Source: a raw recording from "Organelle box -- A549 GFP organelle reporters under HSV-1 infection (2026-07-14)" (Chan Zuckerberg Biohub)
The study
Live A549 human lung adenocarcinoma cells, each well carrying one GFP-tagged organelle marker, are filmed uninfected or infected with mCherry-tagged herpes simplex virus 1 (HSV-1) at MOI 3. For this marker there are 16 control fields (wells A1, B1) and 32 infected fields (wells C1, D1).

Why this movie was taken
It is one no-virus comparison field in that collection, not chosen for any event. Four panels show the same field. Top left: GFP-tagged NCLN, an endoplasmic reticulum marker, as a maximum projection that may not span the cells' whole depth. Top right: label-free phase, one plane. Bottom left: the viral mCherry channel, one plane; no virus was added to this well. Bottom right: Hoechst (DNA), one plane. Spinning-disk confocal, 0.351 µm per pixel. Seven frames, at 0, 3, 6, 9, 12, 15 and 18 h after virus was added to the infected wells; cells can move, divide or detach unseen between frames. Fluorescence is shown at fixed contrast with gamma 0.7 and the brightest parts can saturate. Bleaching, drift and focus are uncorrected.

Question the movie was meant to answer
Without virus, what do the NCLN-GFP signal, cell shape, cell number and nuclei do over 18 h, as a baseline for the infected wells?

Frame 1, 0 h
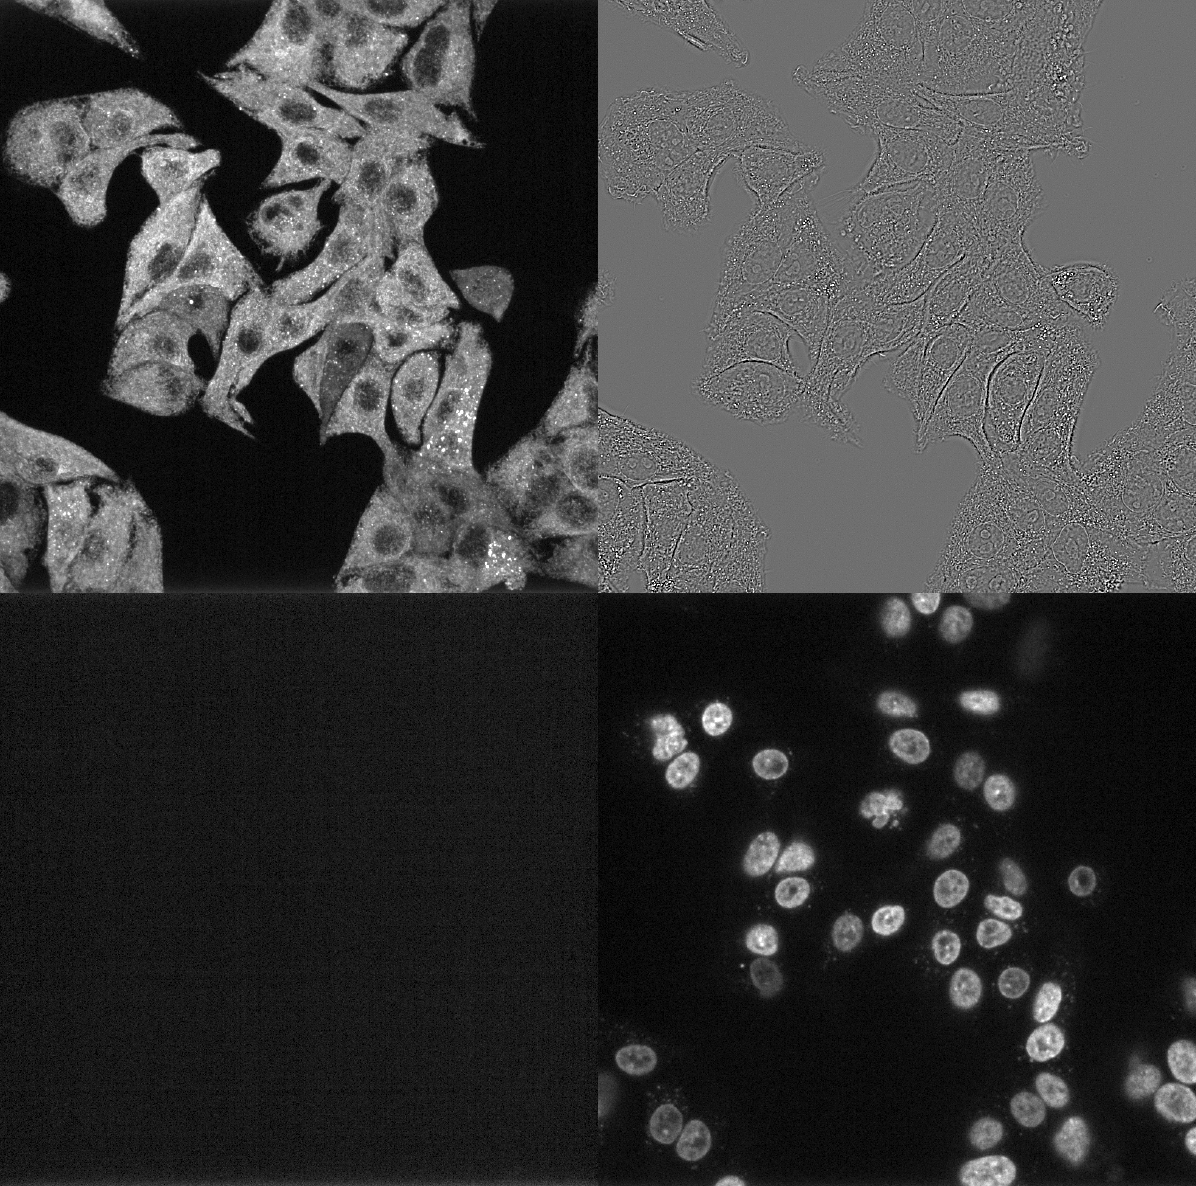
These A549 cells are adherent lung epithelial cancer cells whose endoplasmic reticulum carries GFP-tagged NCLN (nicalin), a membrane protein that, from other work, belongs to the ribosome-associated machinery making multi-span proteins at the ER membrane (PMC7505659). The ER is continuous with the nuclear envelope. HSV-1 depends on both: it replicates in the nucleus, makes its glycoproteins at the ER and exits through the nuclear membranes (PMC8146395 for nuclear replication and egress). This well shows what ER, shape, number and nuclei do without that load.

At the start the cells are spread and attached, forming loose islands that cover about 60% of the field, with open substrate to grow or migrate into. NCLN fills the cytoplasm out to most cell edges, leaves nuclei darker and outlines some nuclear rims, as expected for ER. A few cells are distinctly dimmer, probably expressing less tagged protein. Coarse bright puncta crowd a couple of cells; these could be lysosomes, autofluorescent granules or clustered tag, and the frame cannot separate them.

Most of the roughly 48 nuclei (edge-cut ones included) are smooth ovals with textured chromatin and dark nucleoli, consistent with interphase; I see no clear mitotic figure. One spiky-looking cell has a multilobed, fragmented nucleus, perhaps from faulty division, and a nucleus in the upper-left island is also lobed, so abnormal nuclei exist without virus. The spikes are ER strands: phase shows a thin, ER-poor sheet of this cell, or of overlapping neighbours, beyond them on its lower and right sides. The mCherry channel shows only background.

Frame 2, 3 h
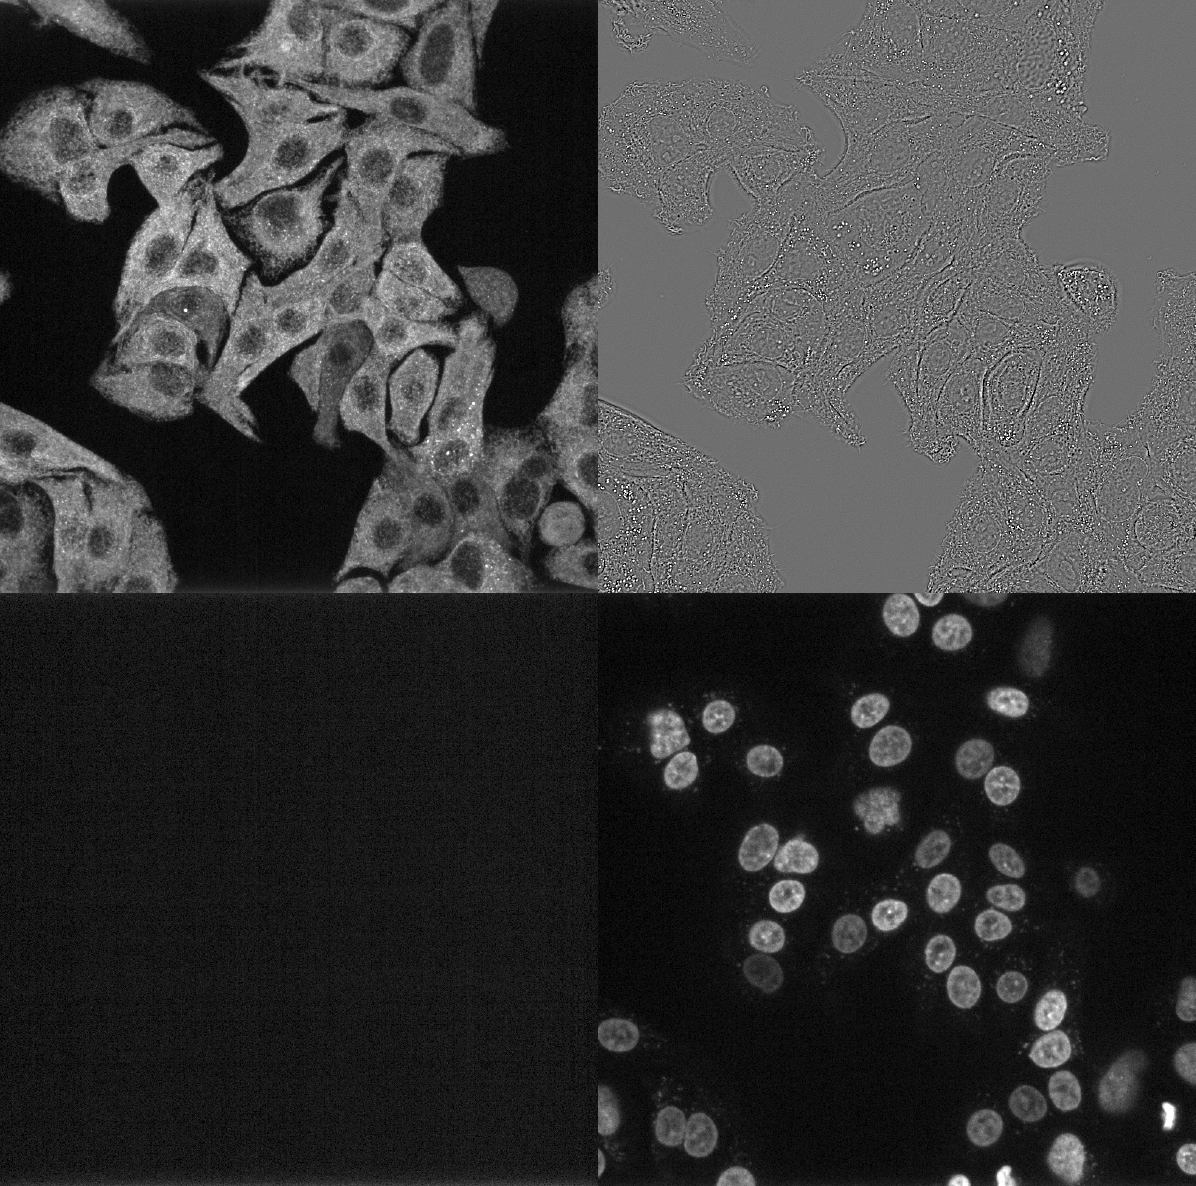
The uninfected cells are still cycling and moving. In the lower-right island one cell has rounded up, its DNA condensed into a bright, compact bar like a metaphase plate seen edge-on. NCLN fills it without a clear dark nucleus, as expected once the nuclear envelope breaks down and its membrane merges into the mitotic ER. At the bottom edge, one large, bright nucleus has given way to two very bright DNA masses, each in its own rounded, NCLN-filled cell on either side of a cleft. These are probably sisters near the end of one division, though the field cuts them off.

In the spiky cell, ER has extended outward, so NCLN now fills a broad polygon, still short of a thin, ER-poor margin. Its separate nuclear lobes now form a larger, still lobed nucleus. It may have been re-spreading after an abnormal mitosis before filming, with its nuclear pieces coming together since, but that mitosis was not seen.

Elsewhere cells shift and extend into open substrate, including the dim wedge-shaped cell, while islands and nuclear number (about 50) hold roughly steady. NCLN keeps its ER pattern but is about 15-20% dimmer in the cytoplasm, and its coarse puncta have diminished; turnover, cell movement, bleaching or focus could explain this. The mCherry channel remains at background.

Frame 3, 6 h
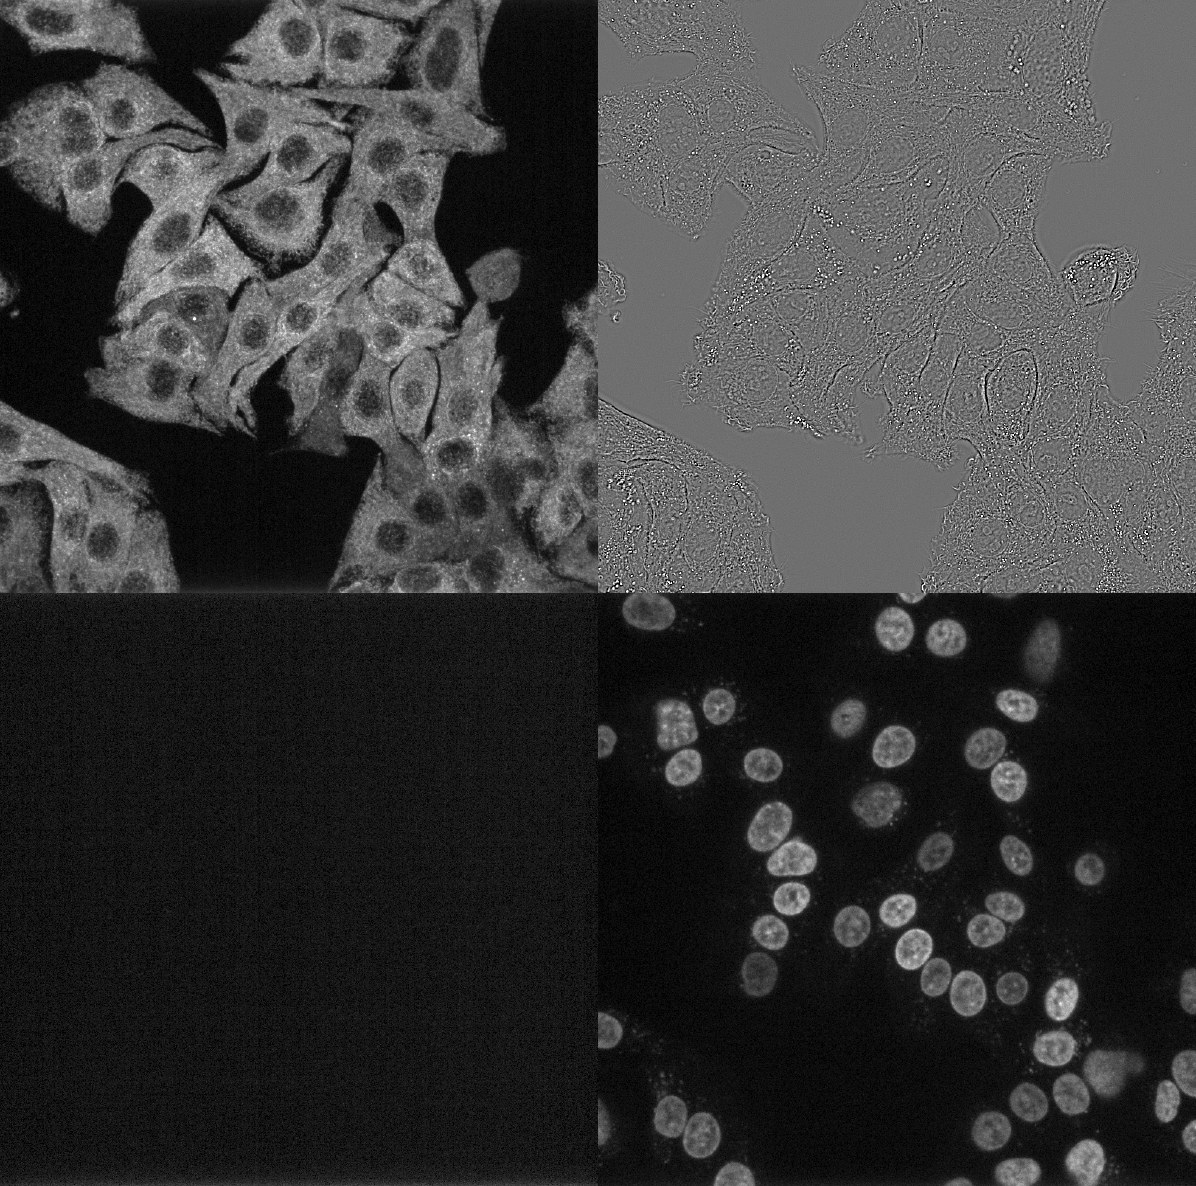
The two divisions suggested at 3 h have probably finished. The lower-right cell is no longer rounded, and a single smaller oval nucleus with decondensed chromatin lies where its metaphase bar was. NCLN again surrounds this dark nucleus, as expected once the ER re-forms the nuclear envelope. Its neighbours were already there at 3 h, so I can identify only one daughter; its sister may have left the field or lie out of plane. At the bottom edge, two interphase-like nuclei, one mostly cut off, have replaced the very bright DNA masses, which supports reading those as mitotic. No condensed figure remains.

The formerly spiky cell's nucleus is now smoother and nearly oval, and NCLN outlines it more clearly. This would fit recovery from an abnormal mitosis, though its earlier lobes may still be partly out of focus. Another blocky, irregular nucleus persists on the left.

Cells keep rearranging: the dim wedge-shaped cell broadens its front into open substrate, and a small gap opens between cells in the upper right of the central island. The isolated rounded cell has not spread. NCLN distribution and nuclear number hold roughly steady, with mCherry at background.

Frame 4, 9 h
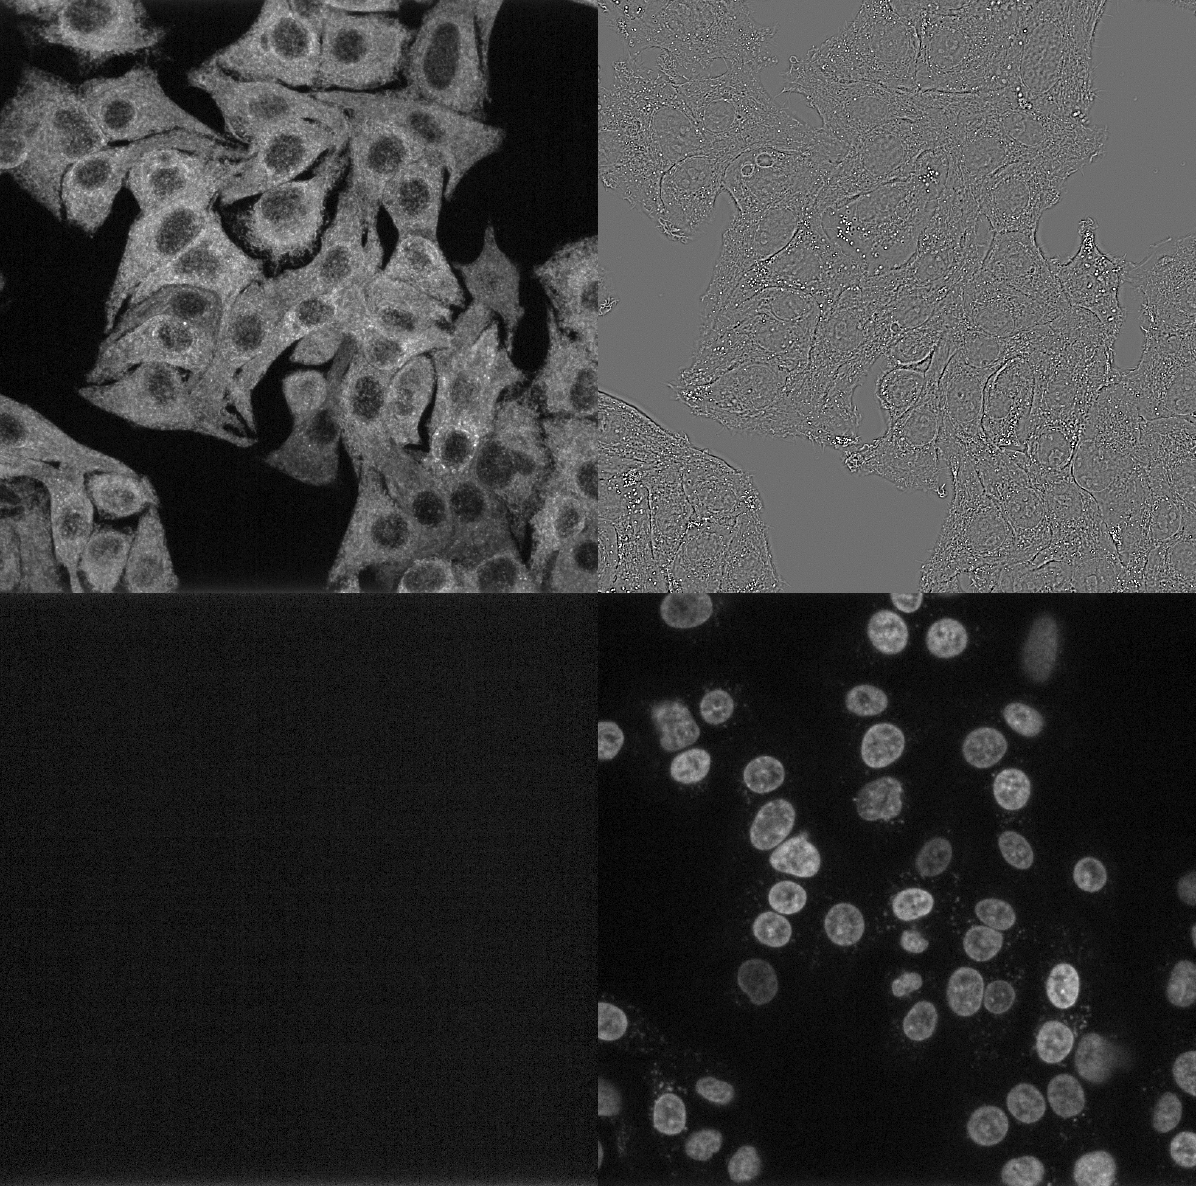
Cells are still dividing and spreading. In the central island's lower notch, one interphase cell has been replaced by two small, rounded cells separated by a gap, each with a small, compact nucleus of about 60-70 µm² where the earlier nucleus was about 200 µm²: probably daughters just after cytokinesis, before their nuclei swell and they flatten. A similar close pair replaces one cell in the lower-left island, probably a second division. Both mitoses fell unseen between frames. NCLN fills the new cells, as expected if each inherits a share of the ER.

The isolated rounded cell has now flattened and extended pointed protrusions, so it was viable and re-attaching. The dim wedge-shaped cell has advanced into open substrate with its nucleus, while the right-hand island also extends outward. The formerly spiky cell's nucleus shows a notch, so its outline is not yet regular.

One upper-left cell of the central island has two round vacuoles in phase, up from one at 6 h; the larger probably excludes NCLN. They could be fluid-filled endosomes. Overall ER pattern holds, with mCherry at background.

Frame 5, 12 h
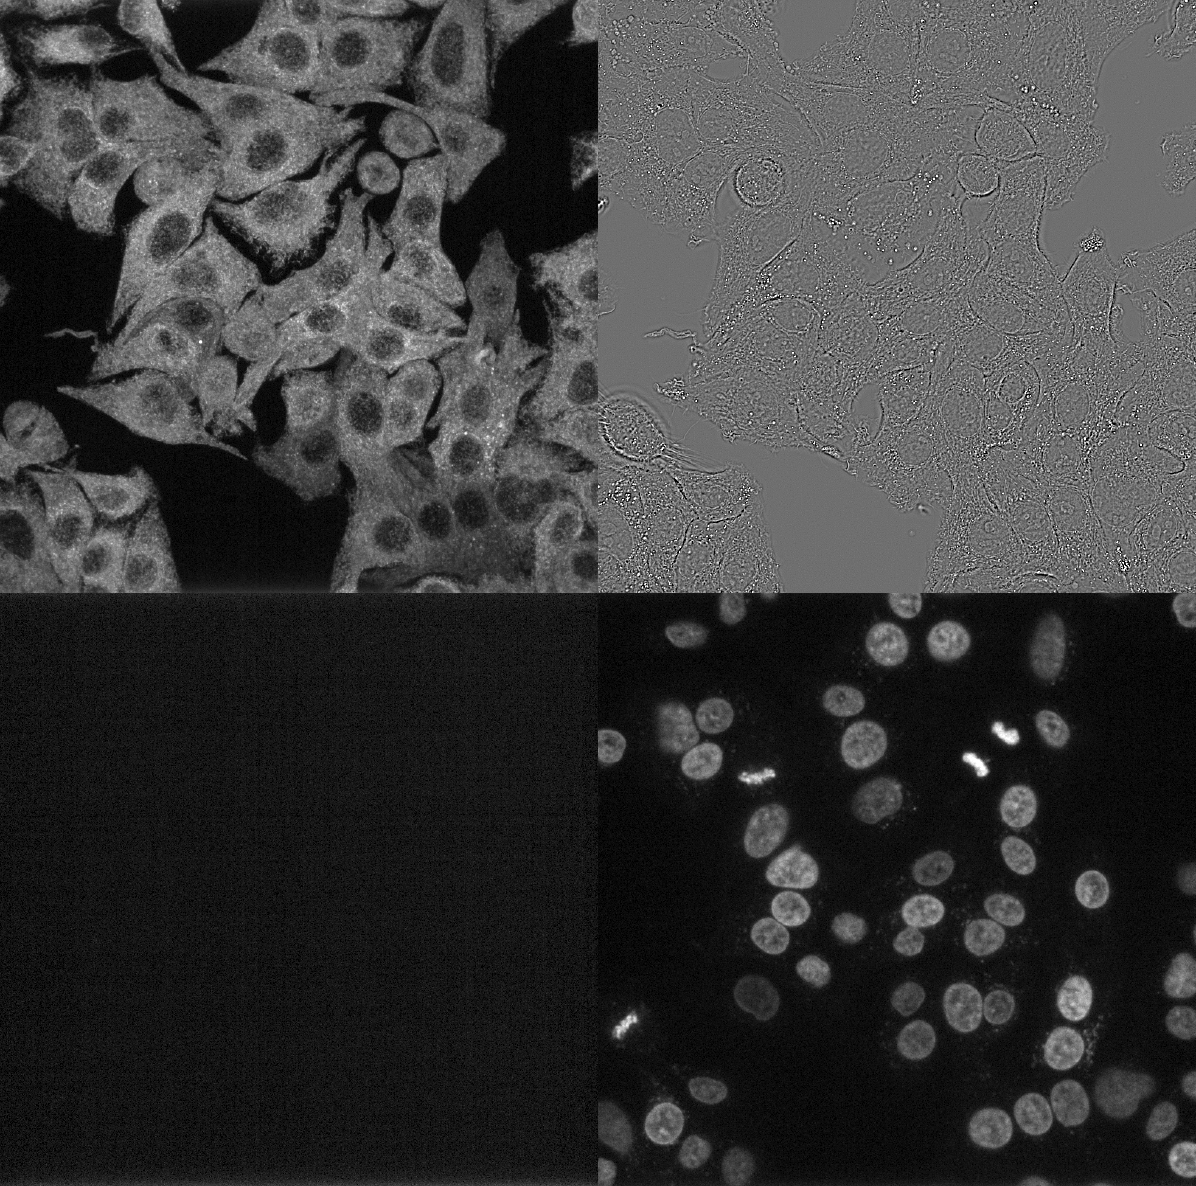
Several cells are dividing at once, so this uninfected population is still actively cycling at 12 h. Two cells have rounded up around bright metaphase plates: one at the edge of the lower-left island, where NCLN leaves a dark slit over the chromosomes because ER is excluded from the spindle region, and one in the upper left. The latter appears to be the vacuolated cell from 9 h, so its vacuoles did not block mitosis.

In the upper right of the central island, one interphase nucleus has given way to two parallel condensed chromatin bars, each in its own rounded, NCLN-filled cell. These are probably telophase sisters, already pinched apart but not yet decondensed. Left of centre, another cell has been replaced by two small cells with small interphase nuclei, a division completed unseen.

The central daughters from 9 h have rounder, larger nuclei, as expected on G1 entry. Cell number is edging up; interphase ER keeps its pattern, and mCherry stays at background.

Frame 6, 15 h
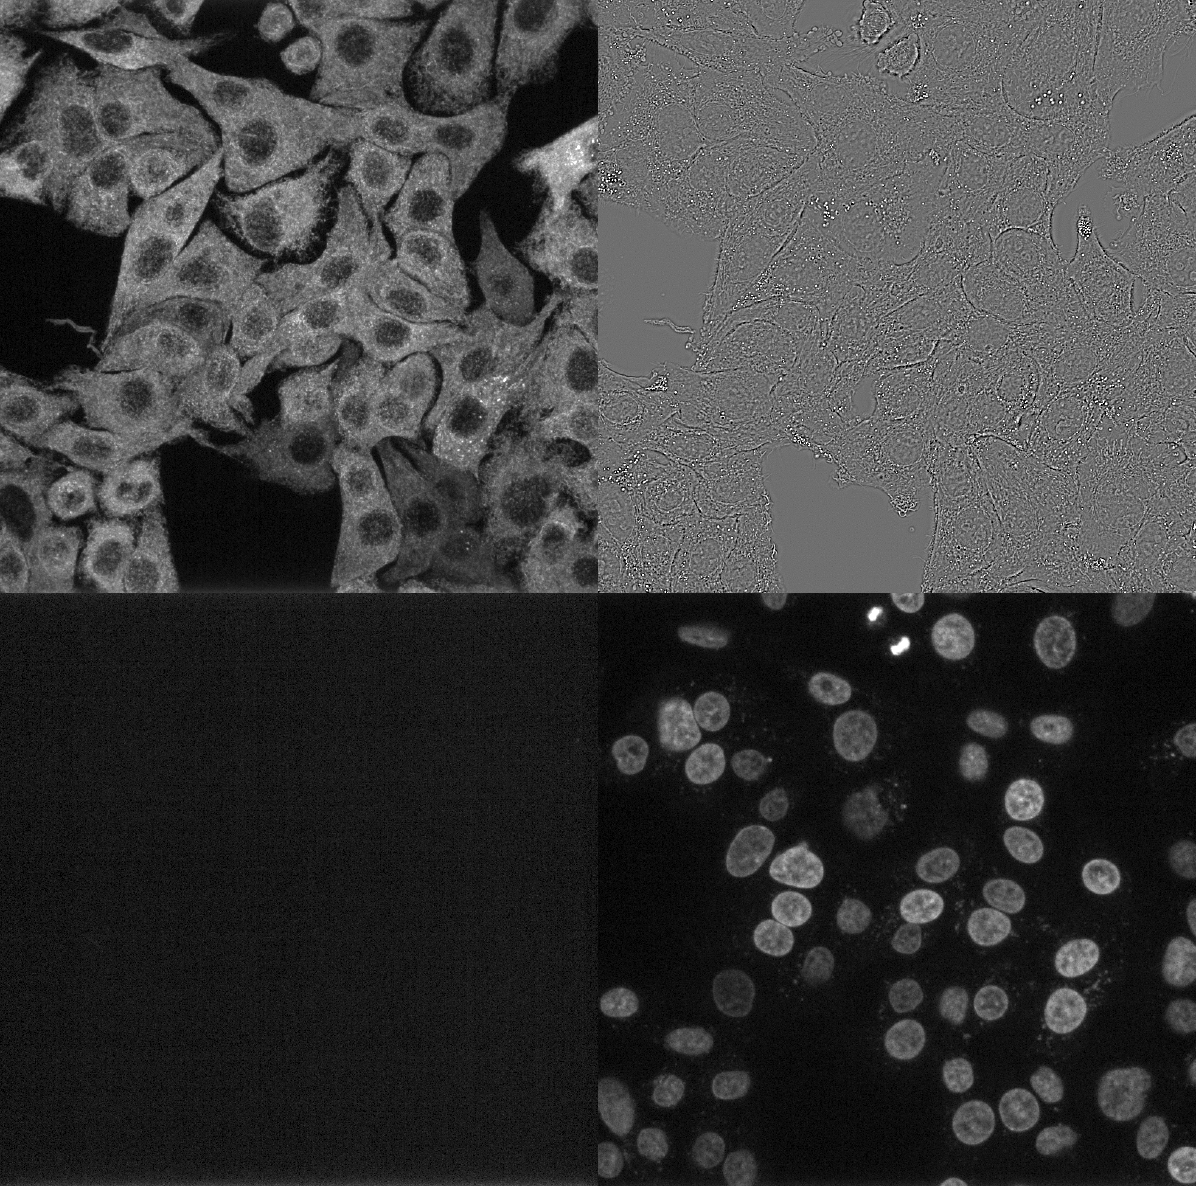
The mitoses seen at 12 h have completed and a fresh round has followed, so proliferation continues. The telophase sisters in the upper right have flattened and now carry small, decondensed nuclei of about 105 µm². Paired small nuclei also replace both metaphase plates, so the formerly vacuolated cell probably divided normally. NCLN surrounds these nuclei, as expected once the ER rebuilds their envelopes.

At the top edge, one interphase cell has become two rounded cells with compact, bright chromatin, probably late telophase. In the lower-left island, two small nuclei have replaced one large one, a division completed unseen; one daughter is still rounded, beside a compact cell probably born by 9 h. Small new nuclei at the lower centre suggest further unseen divisions.

Spreading daughters and their neighbours now bridge the central and lower-left islands, closing part of the open channel. An unusually NCLN-bright cell has spread in from the right border toward the upper-right opening, so immigration also adds cells. In the fringed cell of the central island, ER breaks into strands short of a margin where phase shows no bare substrate, probably a thin, ER-poor lamella. Coarse NCLN puncta persist in a few cells; mCherry stays at background.

